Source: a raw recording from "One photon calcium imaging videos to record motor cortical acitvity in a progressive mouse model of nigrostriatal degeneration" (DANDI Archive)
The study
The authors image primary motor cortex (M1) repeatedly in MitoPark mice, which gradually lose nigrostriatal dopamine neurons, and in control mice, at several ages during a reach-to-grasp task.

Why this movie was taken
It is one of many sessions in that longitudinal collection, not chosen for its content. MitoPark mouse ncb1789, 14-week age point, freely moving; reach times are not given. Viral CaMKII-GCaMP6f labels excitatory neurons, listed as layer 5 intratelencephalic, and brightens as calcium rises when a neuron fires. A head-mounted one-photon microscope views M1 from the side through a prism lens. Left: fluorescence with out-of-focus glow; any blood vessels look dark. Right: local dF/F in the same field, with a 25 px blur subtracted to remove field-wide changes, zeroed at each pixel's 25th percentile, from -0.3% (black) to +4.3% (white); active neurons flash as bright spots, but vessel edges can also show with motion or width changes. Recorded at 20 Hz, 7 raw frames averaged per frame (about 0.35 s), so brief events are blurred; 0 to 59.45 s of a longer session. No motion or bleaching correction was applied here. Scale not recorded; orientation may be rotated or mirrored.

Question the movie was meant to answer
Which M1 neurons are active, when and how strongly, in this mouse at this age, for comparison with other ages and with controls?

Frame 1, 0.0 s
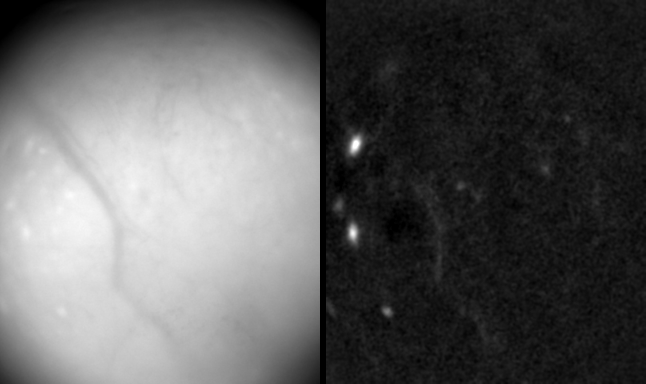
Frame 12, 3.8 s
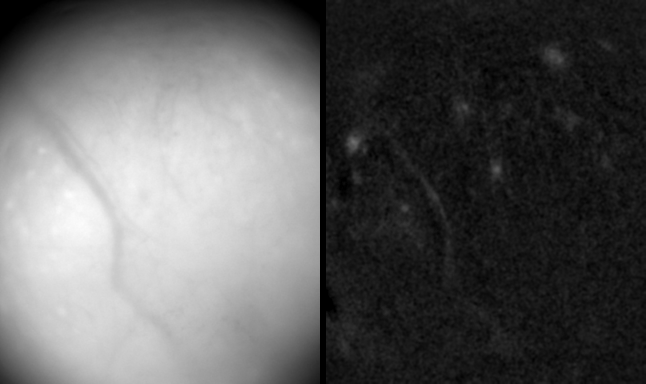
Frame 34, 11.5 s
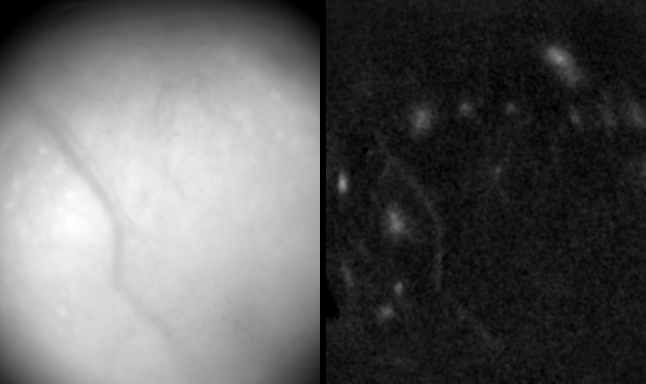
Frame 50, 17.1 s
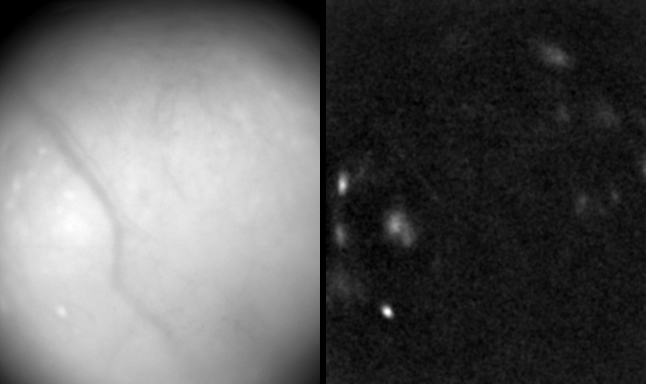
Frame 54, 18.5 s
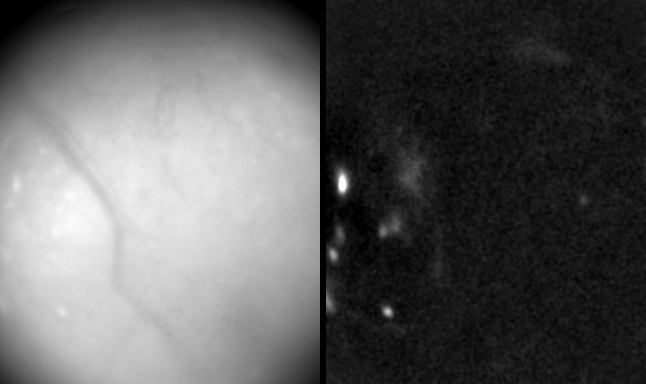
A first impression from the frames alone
Two groups of neurons may alternate over tens of seconds. Seen: the upper edge neuron and the broad source near the vessel share almost the same two active epochs (about 10 to 24 s and 37 to 57 s), and the lower neuron's three large events (14.0, 38.5, 53.5 s) all fall inside them. A different set appears mainly outside them: the edge cell beyond the upper edge neuron (0.0, 24.8, 59.5 s), the lower of the opening pair (0.0, 25.5 to 30 s), the upper-end cells (0 to 4, 29.7, 57.4 s) and a small cell across the vessel (35.0, 56.0 s). The population at the end resembles that at the start. Inference: M1 may switch between two subnetworks with behavioural or arousal state, rather than turning over at random. The notes list the recurrences but not this shared alternation. Caveats: only about two cycles are seen, groups were chosen after viewing, the lower neuron is moderately active at 0.0 s, and the lower edge cell spans both epochs. Slow focus changes with posture could also favour different cells.

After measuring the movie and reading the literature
Two neuron groups alternate: not shown by this clip
In one minute of mouse motor cortex imaging, three bright sources (two neurons and a blurred glow) are active together in the same two periods, but the claim that a second set of neurons takes over in between is no stronger than chance and is exaggerated by the picture's background subtraction.

The claim needs two groups, each coherent, that oppose each other beyond chance, repeatedly and with state. The opposition tests came out against it, and alignment to reaches or arousal could not be run because neither is given.

What is seen is that three of three named sources share two bouts. The upper edge neuron is above 1% dF/F from 10.2 to 22.8 s and, nearly continuously, from 36.8 to 55.7 s. The broad source follows it (r = 0.77), and all three lower-neuron onsets fall inside. Demixing and other backgrounds keep this. But the trio was chosen after viewing: corrected over 890 well-separated triples, p is 0.095. Shared epochs are real; a bound ensemble is not established.

The second group is not established. Its core cells correlate at 0.23 to 0.43. The group averages correlate at -0.56, yet 20% of rigid lags do as well; without the blur the value is -0.25, matched by 29%. Two of ten second-group onsets fall in upper-edge-on time against 5.2 expected (p 0.31), and three of 18 other sources oppose the trio against 2.5 expected. With perfect exclusion simulated, these tests would succeed in only 60-66% of runs, so two cycles cannot disprove alternation either.

The processing can produce part of it. At 217 grid points away from listed cells but near the trio, median correlation with the trio is -0.28 in the right panel and +0.22 before blur subtraction; far points stay near zero. The cell at (12,205) goes from -0.33 to +0.09. Other cells keep -0.29 to -0.44, so their quiet during the bouts is real, just not beyond chance. Averaging seven frames cannot create tens-of-seconds bouts, but the one-minute excerpt limits the evidence to two cycles. Motion, vessel contrast and sharpness do not differ between states.

Against my reading: shared structure exceeds independently shifted traces (p about 0.009) and groups learned on one half predict opposition in the other (p 0.011, uncorrected). The same mouse at 16 weeks shows full-clip opposition beyond the null. However, structure survives removal of the trio (p 0.015), and the split-half result repeats in 0 of 5 other movies.

The nearest work opened, PMC6458908, already reports oppositely phased neurons at slow timescales linked to arousal in mouse prefrontal cortex. The source preprint describes reach-aligned clusters and synchrony; I found no slow alternation in the passages read. Nothing is left as demonstrably new. Verdict: a shared bout pattern in three sources, with alternation unproven and inflated by display processing.

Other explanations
1) Real opposed subpopulations following behaviour or arousal. For: split-half p 0.011 in the main movie, residual unblurred r, published precedent. Against: named-group tests fail; 0 of 5 other movies hold across halves. Needs full session with video, which cannot be run here. About 0.15.
2) Focus or posture favouring different cells. For: sub-pixel shifts; (26,232), (84,237), (146,211) rise at 25.7-26.8 s as dx reaches about 0.6 px. Against: no state difference in motion, vessel contrast or sharpness. Small axial shifts not excluded. About 0.05.
3) Trio coactivity itself is chance (compatible with the best explanation). For: selection-corrected p 0.095; tightest triple is a different one (min r 0.67, p 0.007). Against: 2 of 2 bouts, 3 of 3 lower-neuron onsets inside. About 0.35. Shared glow is unlikely: at least about 67 px apart, and the broad source dips near 19 s while upper edge peaks.

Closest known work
Nearest: PMC6458908 (Okun et al. 2019, passages opened): mouse medial prefrontal spiking; at slow timescales about 30% of neurons prefer the opposite phase, linked to pupil/arousal, citing two populations coupled positively and negatively to arousal. Same kind as the proposed interpretation; differs in area, method, long recordings, measured arousal. What would be left as new is only M1 in a MitoPark mouse, and that is not shown.
PMC13252005 (source preprint, opened in part): same data; up- and down-modulated cells and clusters are reach-aligned; slow alternation not found tested.
PMC11934222 (passages opened): anticorrelated rat frontal pairs in nonREM sleep; UP-state timescale, different state.
PMC8853659 (search opening only): diverse pupil-linked effects on cortical populations; not opened.

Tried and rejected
Focus or motion as the switch: no state difference. Full-clip right-panel clustering, p 0.0085 for cross-group correlation: not relied on, as it includes halo; demixed p 0.045. (47,266) looked like the strongest opposed cell when demixed (-0.56, none of 152 lags as low) but is -0.20 unblurred; DCT demixing can leave halo. Far-mean correction can leave positive glow (median +0.22 near the trio), so it may hide some true opposition. The onset detector misses slow rises (none for upper edge and broad source) and events at 0 s. The first onset script crashed and was rerun. My three hand-picked cell-free points overstated the halo and were replaced by a grid. Population correlation tests also found shared structure in several other movies (fraction of pairs above 0.5, p 0.003-0.03). Not done: registration to week 16, reach or arousal alignment (no times or video given), full session.

